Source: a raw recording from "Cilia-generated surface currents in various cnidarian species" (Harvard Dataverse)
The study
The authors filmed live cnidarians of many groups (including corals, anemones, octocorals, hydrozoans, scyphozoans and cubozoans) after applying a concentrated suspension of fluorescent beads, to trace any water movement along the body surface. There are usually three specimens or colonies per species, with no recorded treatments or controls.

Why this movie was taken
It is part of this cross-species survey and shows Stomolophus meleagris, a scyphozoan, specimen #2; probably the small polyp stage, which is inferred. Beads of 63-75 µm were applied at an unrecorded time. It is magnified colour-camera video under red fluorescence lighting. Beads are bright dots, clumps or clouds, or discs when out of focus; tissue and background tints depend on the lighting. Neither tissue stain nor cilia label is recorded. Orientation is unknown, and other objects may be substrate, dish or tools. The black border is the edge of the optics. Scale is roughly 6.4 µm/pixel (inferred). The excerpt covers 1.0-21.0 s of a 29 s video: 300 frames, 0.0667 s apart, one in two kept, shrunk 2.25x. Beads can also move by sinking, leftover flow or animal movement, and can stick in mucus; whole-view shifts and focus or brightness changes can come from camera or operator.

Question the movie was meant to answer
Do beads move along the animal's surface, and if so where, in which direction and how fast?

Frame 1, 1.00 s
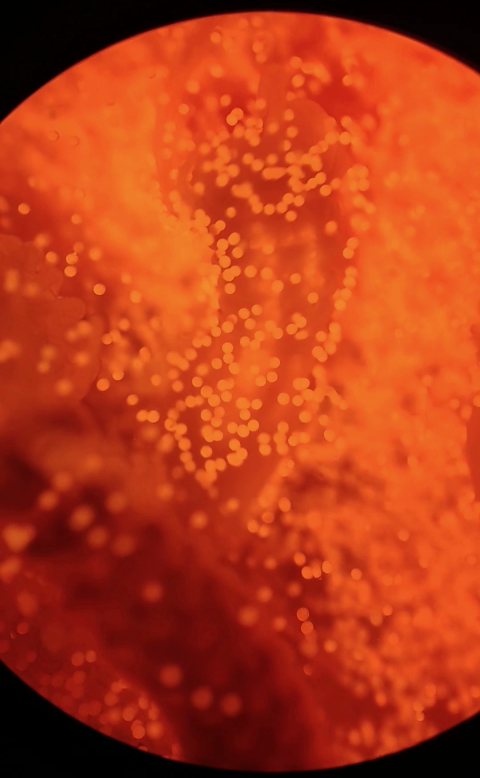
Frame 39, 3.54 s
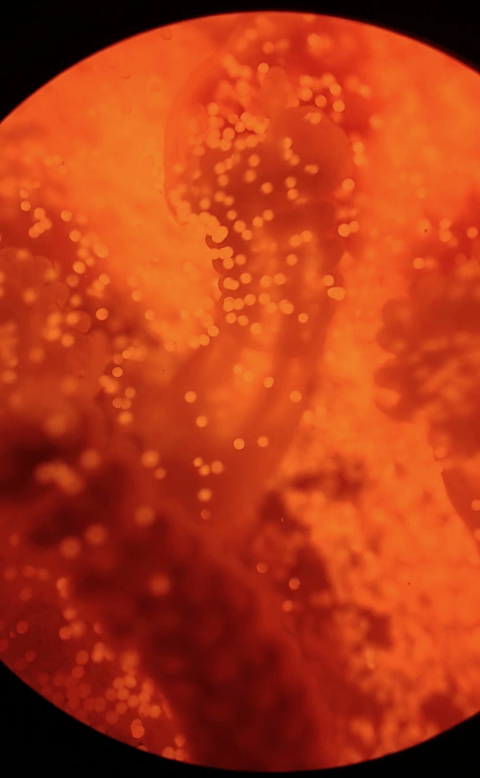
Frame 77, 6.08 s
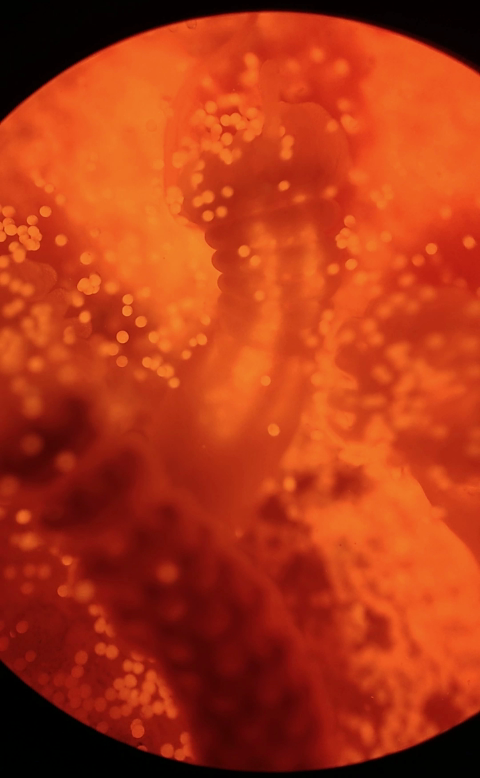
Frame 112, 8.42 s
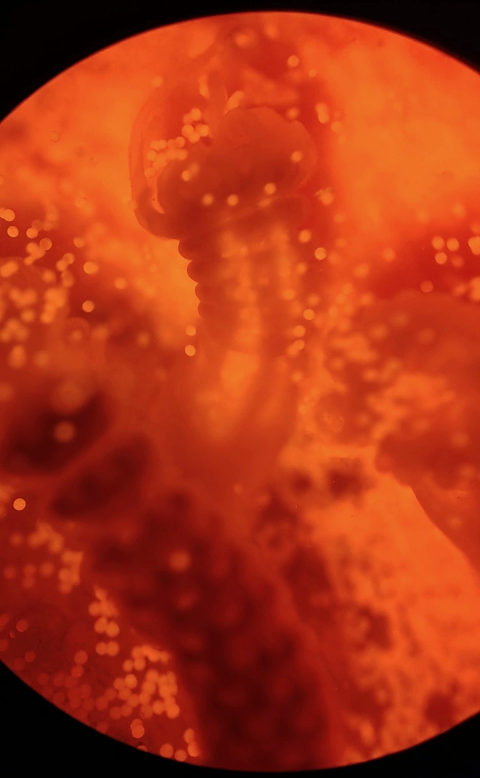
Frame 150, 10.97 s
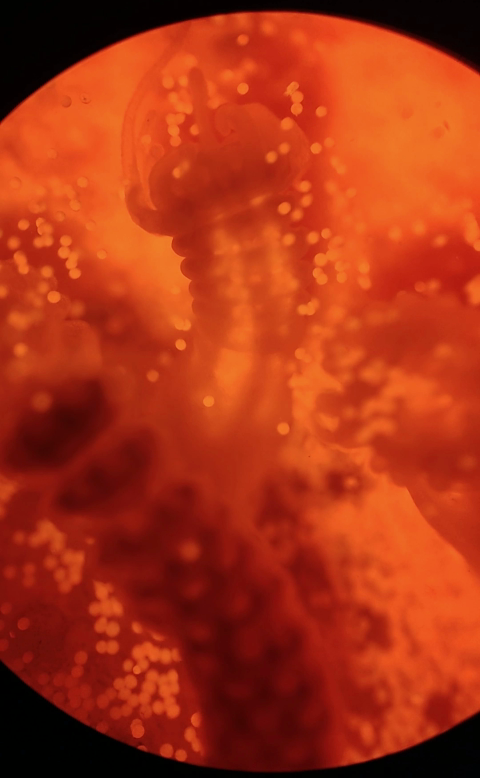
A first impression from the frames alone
Sustained base-to-crown surface transport runs across an apparently strobilating body. Frames: beads leave the base, climb the stalk and clear it by about 6 s. Later arrivals still climb at 21 s, mostly at 0.3-0.5 mm/s by the inferred scale and hand-tracking in the notes. The direction does not reverse during the body bends or when the neighbour closes in, and beads on the lower substrate lie still. Inference: an epidermal ciliary stream is the best fit. The added interest is that it crosses the scalloped upper stalk without visible interruption. If those bulges are strobilation furrows, the outer epithelium keeps one transport polarity while the body is being divided into ephyrae. Shared flow from neighbours is not excluded.

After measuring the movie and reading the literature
Beads climb a dividing jellyfish polyp's body
On one jellyfish polyp that appears to be dividing into baby jellyfish, beads keep moving along the body from foot to crown, over the ring-shaped grooves, which the study's own paper already reports for this stage and species.

The decisive tests, stopping the cilia or putting an inert rod in the same place, cannot be made with these movies. What follows is one animal, with the cause resting largely on the source paper.

The focal animal is a column with a thick lobed crown and regular, persistent bulges beneath it. It looks like a strobila, a polyp segmenting into young medusae, but the archive does not record the stage.

The motion is real. On the stalk 249 track-epochs move toward the crown and none away, once the moving neighbour is masked; an unmasked, wider count gave 90-92% up in the middle of the movie. Another 140 are static or slow. Most have the low contrast of tissue folds, but 9 of 62 after frame 100 are bead-like. Of 111 tracks entering the grooved zone, 64 passed, 42 were lost while still climbing, 5 were lost while slow and none turned back. Six of the full passages last to the final frame.

Speed was 0.44 mm/s in the first 3 s and 0.23-0.32 afterwards, and 20% less if the camera ran at 24 frames/s. The drop and early drift elsewhere suggest that leftover flow helped at first. Later, upward speed falls from 0.29 mm/s at the body's right edge to 0.10 farther out, as expected if the body drives the flow, although it does not reach zero and neighbours may contribute. Settled beads are still, which excludes camera drift only.

Over the grooves, paired speed was 0.92 of that on the smooth stalk (55 tracks, p=0.08), so a small slowing is possible. Close-ups show beads crossing from bulge to bulge. The beads are about half a bulge wide, so beat direction inside each groove is untested, and the flat view does not give height above the skin.

Two other specimens in three movies, all with smooth focal polyps, show mainly the same direction: 58/10, 30/0 and 43/0 tracks toward/away. Two of the ten opposing ones were checked and look like blurred beads off the surface. The grooved case itself is not repeated.

The source paper already reports oriented surface currents in strobilae of this species, foot-to-mouth flow in its polyps, and surface cilia on them. Whether this movie is in its Supplementary Fig. 4 or Movie 2 could not be checked. What remains is a small detail about the grooves. The finding is real, the ciliary reading is the best one, and it is already published by the authors.

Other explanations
1. Leftover application flow. For: speed drops from 0.44 to 0.23-0.32 mm/s; early drift off the stalk. Against: climbing continues to 21 s and is fastest near the body. Likely adds in the first 3-4 s; main cause about 5%.
2. Neighbours' currents. For: they are close, and upward motion far to the right stays at 0.10 mm/s. Against: focal direction does not change as the neighbour closes in; beads over the neighbour go left and down, partly with its own body. Main cause about 5%; some contribution not excluded.
3. Buoyancy or sinking. Against: settled beads lie still; beads are near-neutral, sinking under 1 cm/min, i.e. 0.17 mm/s; opposing blurred beads in other2. About 2%.
4. Bulges are contraction wrinkles. For: stage not recorded. Against: regular, persistent, thick lobed crown, other focal polyps smooth. About 15%; affects the strobila claim, not the flow.

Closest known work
PMC13111671 (opened, in part): same species and dataset, oriented surface currents on strobilae and foot-to-mouth transport in polyps. Left as new: only the direction count and speed across the grooves in one animal, not found in the parts read.
PMC4334923, PMC10988111, PMC4415277, PMC8452738 (not opened; openings only): scyphozoan development or strobilation, no surface flow in the parts seen. Four searches found nothing closer.

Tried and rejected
My first reading of the opposing tracks in other2 as linking errors was wrong: the two checked are followed steadily and look like blurred beads. The wide-box count (90-92% up) included the neighbour and was replaced by a masked track count. The list of 50 full passages is conditioned on success and was replaced by the fate of all 111 entries. The neighbour as an opposite-facing control was weak: its tissue moves at up to about 20 px/s and few beads are trackable. Settled beads test camera drift, not bulk water.
Raw data handling: the movie is a flat projection with one frame in two kept, so depth and distance above the skin are not measured, and 'surface' rests on focus and position. Frame skipping cannot make a fixed direction here (about 4 px per frame, with smooth paths), no averaging was used, and the 20 s excerpt leaves out the first second and the last 8 s.

